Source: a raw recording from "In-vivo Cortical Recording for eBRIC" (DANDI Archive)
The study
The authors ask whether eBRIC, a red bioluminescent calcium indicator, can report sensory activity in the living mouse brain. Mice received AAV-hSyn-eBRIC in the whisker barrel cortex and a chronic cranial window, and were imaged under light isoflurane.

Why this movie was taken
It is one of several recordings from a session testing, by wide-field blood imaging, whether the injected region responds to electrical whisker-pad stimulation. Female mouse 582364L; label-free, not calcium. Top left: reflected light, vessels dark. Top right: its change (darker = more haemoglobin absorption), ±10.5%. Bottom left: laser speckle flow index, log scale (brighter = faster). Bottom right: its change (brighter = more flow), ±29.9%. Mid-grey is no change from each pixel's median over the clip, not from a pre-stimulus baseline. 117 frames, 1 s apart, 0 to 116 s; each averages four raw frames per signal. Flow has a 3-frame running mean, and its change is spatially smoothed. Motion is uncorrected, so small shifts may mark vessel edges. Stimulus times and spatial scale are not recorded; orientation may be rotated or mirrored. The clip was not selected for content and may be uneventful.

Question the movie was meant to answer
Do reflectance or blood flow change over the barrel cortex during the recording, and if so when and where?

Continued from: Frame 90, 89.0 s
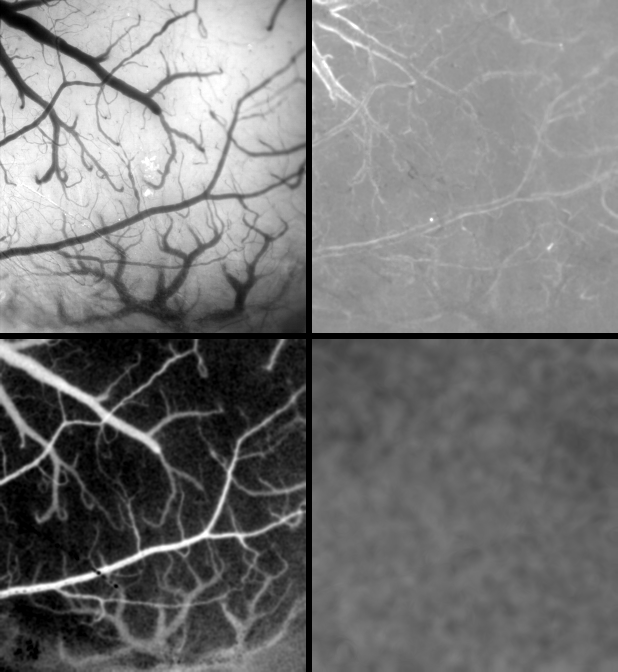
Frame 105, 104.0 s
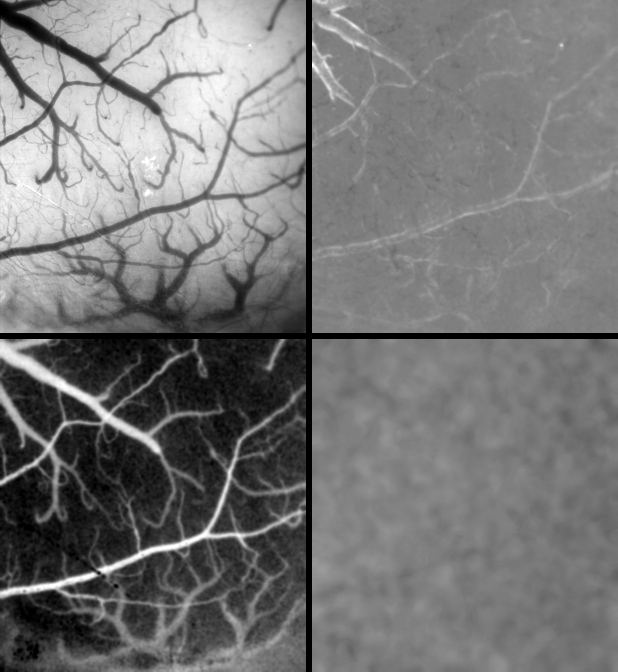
The cortical circulation climbs out of its low-flow state in swings, but the long artery does not relax with it. Flow first recovers to about 2% below its clip median at 90 s, falls back to about 9% below by 93 s, and stays low through 96 to 97 s. It returns to about 2% below at 99 to 100 s, drops again at 102 s and is about 1% below by 104 s, each time across nearly the whole field. Blood content follows: the parenchyma absorbs more light around 91, 99 and 104 s than at 95 to 96 s, so its capillaries are probably refilling, and the finer venous branches lose much of their pallor.

Pale lines still border the long artery and its ascending branch at 104 s, and the artery stays 2 to 3% narrower than its clip median. Flow along part of it now lags the tissue as a faint streak, clearest at 102 s, whereas this artery stood above the tissue in the early crests. That supports sustained narrowing, with smaller arterioles relaxing or arterial pressure recovering downstream of its tone. The broad trunk and neighbouring vein keep pale borders and remain narrow, so they may still be underfilled. No barrel-sized focus appears.

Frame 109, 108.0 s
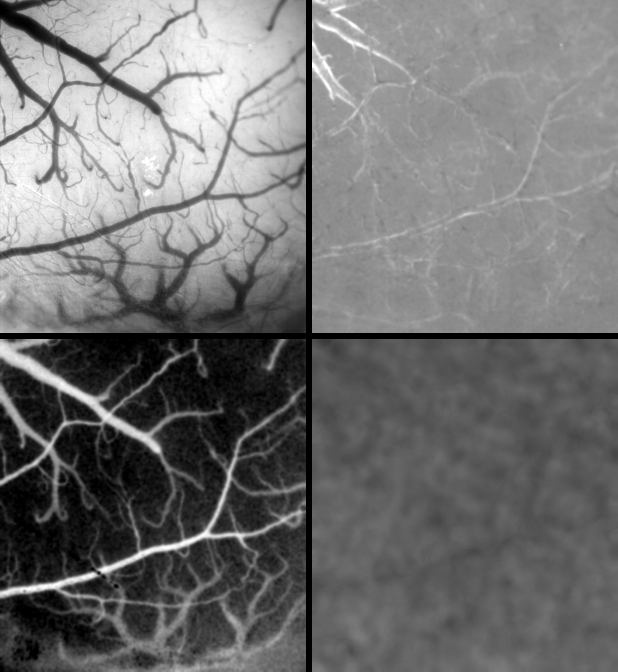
The cortical circulation makes one more brief swing and falls back into low flow. Flow edges above its clip median at 105 s, is about median at 106 s, then drops across the whole field by 107 s and further by 108 s. Blood content tracks it: the parenchyma absorbs most at 105 s and less at 107 to 108 s, so capillaries probably fill and then empty. Fine vessels and venous branches on the long artery's side of the broad trunk and its neighbouring vein darken briefly at 105 s and are pale by 108 s, again following the widespread cycle.

The long artery's pale lines and narrowed lumen persist through the crest, suggesting that its tone outlasts these swings. As flow falls, the artery and then its ascending branch drop proportionally slightly more than the tissue, but the artery does not narrow further, so lower arterial pressure or smaller arterioles probably drive the fall. The broad trunk narrows slightly and its pale borders strengthen, suggesting less venous filling. No barrel-sized focus appears.

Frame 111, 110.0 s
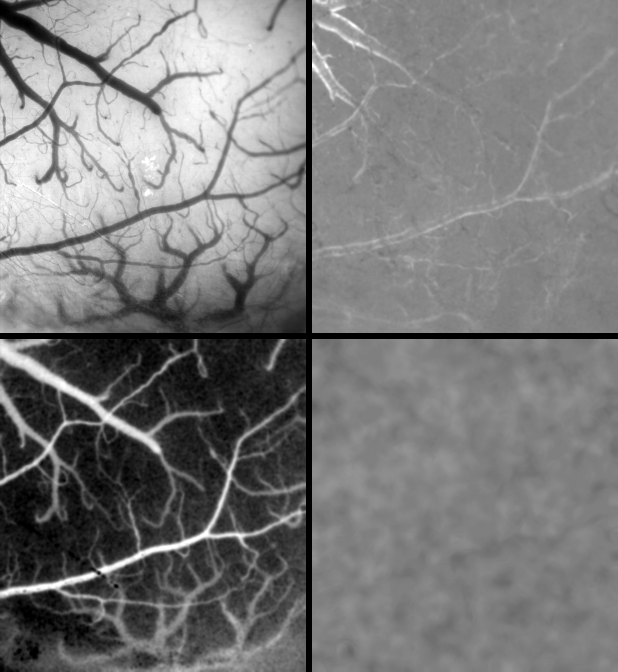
The cortical circulation rebounds once more: flow begins to recover at 109 s and reaches about its clip median across nearly the whole field by 110 s. So fast and broad a refill fits recovering arterial pressure or relaxing small arterioles. Blood content rises with it, as the parenchyma absorbs more light at 110 s than at 108 s, and the broad trunk's side branch and many fine venous branches lose their pallor, probably because they refill.

The long artery does not relax with this upswing. Pale lines still border it and its ascending branch, its lumen stays about 3% narrower than its clip median, and part of the artery remains a faint low-flow streak against the recovered tissue, although the branch's own streak has faded. This again supports sustained tone in the large artery, with the quick swings set by pressure or smaller vessels. The broad trunk and neighbouring vein keep strong pale borders, so they probably remain underfilled. No barrel-sized focus appears, so a whisker response remains unsupported.

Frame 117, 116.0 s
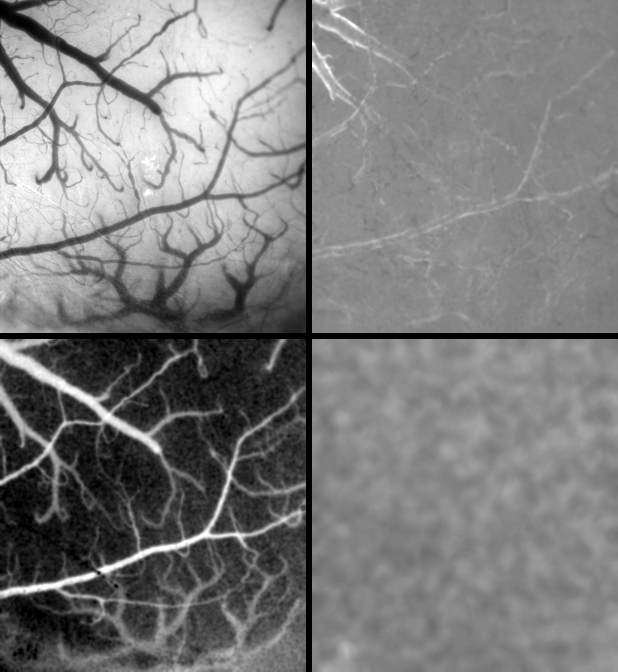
The cortical circulation makes one last dip and recovery: flow is near its clip median at 110 to 111 s, falls across the whole field to a shallow low about 3% below at 113 s, then climbs to slightly above median almost everywhere by 116 s. Fluctuating arterial pressure or coordinated small-arteriole tone would explain so broad a swing. Blood content changes little, so the capillaries probably refill only modestly.

The long artery's low-flow streak is clear during the dip and is gone by 115 to 116 s, so its flow catches up with the tissue. It does so without the artery relaxing: the artery and its ascending branch both stay 2 to 3% narrower than their clip medians, although the branch's pale lines look fainter. The broad trunk and neighbouring vein keep pale borders, while mixed fine-vessel edges point to some motion. The window-edge spot returns, but it remains too isolated to interpret.

Over the recording, flow and blood content do change: early raised flow gives way to a low-flow state from about 68 s and then partial recovery, with quick swings throughout. Beneath these, the large arteries and veins narrow steadily and do not recover. These changes are widespread, and no barrel-restricted response is evident.

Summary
Pial arteries feed arterioles and capillaries in the mouse barrel cortex, and veins drain them. Smooth muscle tone and arterial pressure together set how much blood passes through and how much the vessels hold. The cortex began with wide vessels and much blood: flow rose to about 17% above its clip median by 11 s, surged to 22% at 24 to 25 s, and fell to a trough near 33 s. Further crests came at about 38 to 40 s and 50 to 51 s, the long artery often standing above the tissue, before a low at 55 to 56 s. Quicker swings followed. From about 68 s flow stayed mostly below its clip median, lowest (about 15% below) at 87 s, then recovered in swings from 90 s, with dips until 113 s and slightly raised flow at 116 s. Parenchymal blood content usually moved with flow. Beneath the swings the large vessels narrowed smoothly: the long artery lost about 11% of its width, most of it by 60 s, and large veins about 10 to 16%. Dark vessel edges therefore gave way to pale ones, with motion contributing little along the large vessels.

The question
Yes, both signals change, but the movie only partly answers the question. Flow and absorption are raised early (0 to 28 s); flow crests near 24 to 25, 38 to 40 and 50 to 51 s, has deep troughs near 55 to 56 and 87 s and a shallow one at 113 s, and partly recovers by 116 s. The changes span nearly the whole window, sometimes stronger along arteries or around the broad trunk. No sustained, barrel-sized patch appears; the fine-vessel cluster at 58 to 66 s had no matching local flow rise and followed the widespread cycle. A trial patch added to the central tissue for 5 s was found at about 6% flow or 1% absorption, but not at 4% flow or 0.5% absorption. Without stimulus times, the movie can neither show a whisker response nor rule out one that is small or widespread.

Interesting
First, large-vessel calibre separates from tissue perfusion: the long artery narrows even while flow surges at 24 s and stays narrow while flow recovers after 90 s. Two other recordings of this session also begin with high flow and wide vessels that narrow. That suggests a drift tied to the start of recording, such as lightening anaesthesia, since isoflurane dilates vessels in a dose-dependent way (PMC6772066), rather than a stimulus response. I am confident of the narrowing but not of its cause; logging anaesthetic dose, carbon dioxide and arterial pressure would test it.

Second, the rhythm is irregular. The main crests from 24 to 51 s come 13 to 14 s apart, but later ones mostly 6 to 11 s apart, spanning the roughly 0.1 Hz of arteriolar vasomotion (PMC10942987). Pressure, breathing or anaesthetic fluctuations may be mixed in. I am confident of the swings but not of their cause; longer recordings with respiration, pressure and EEG, compared with an awake session, could separate these.

Third, the veins widen slightly, by a few tenths of a percent, with each flow crest, whereas the large arteries do not. The veins may be filling passively while smaller arterioles or pressure drive the swings. Confidence is low to moderate because the changes are so small; high-resolution diameters of arterioles and veins, plus two-wavelength imaging to separate blood volume from oxygenation, would test it.

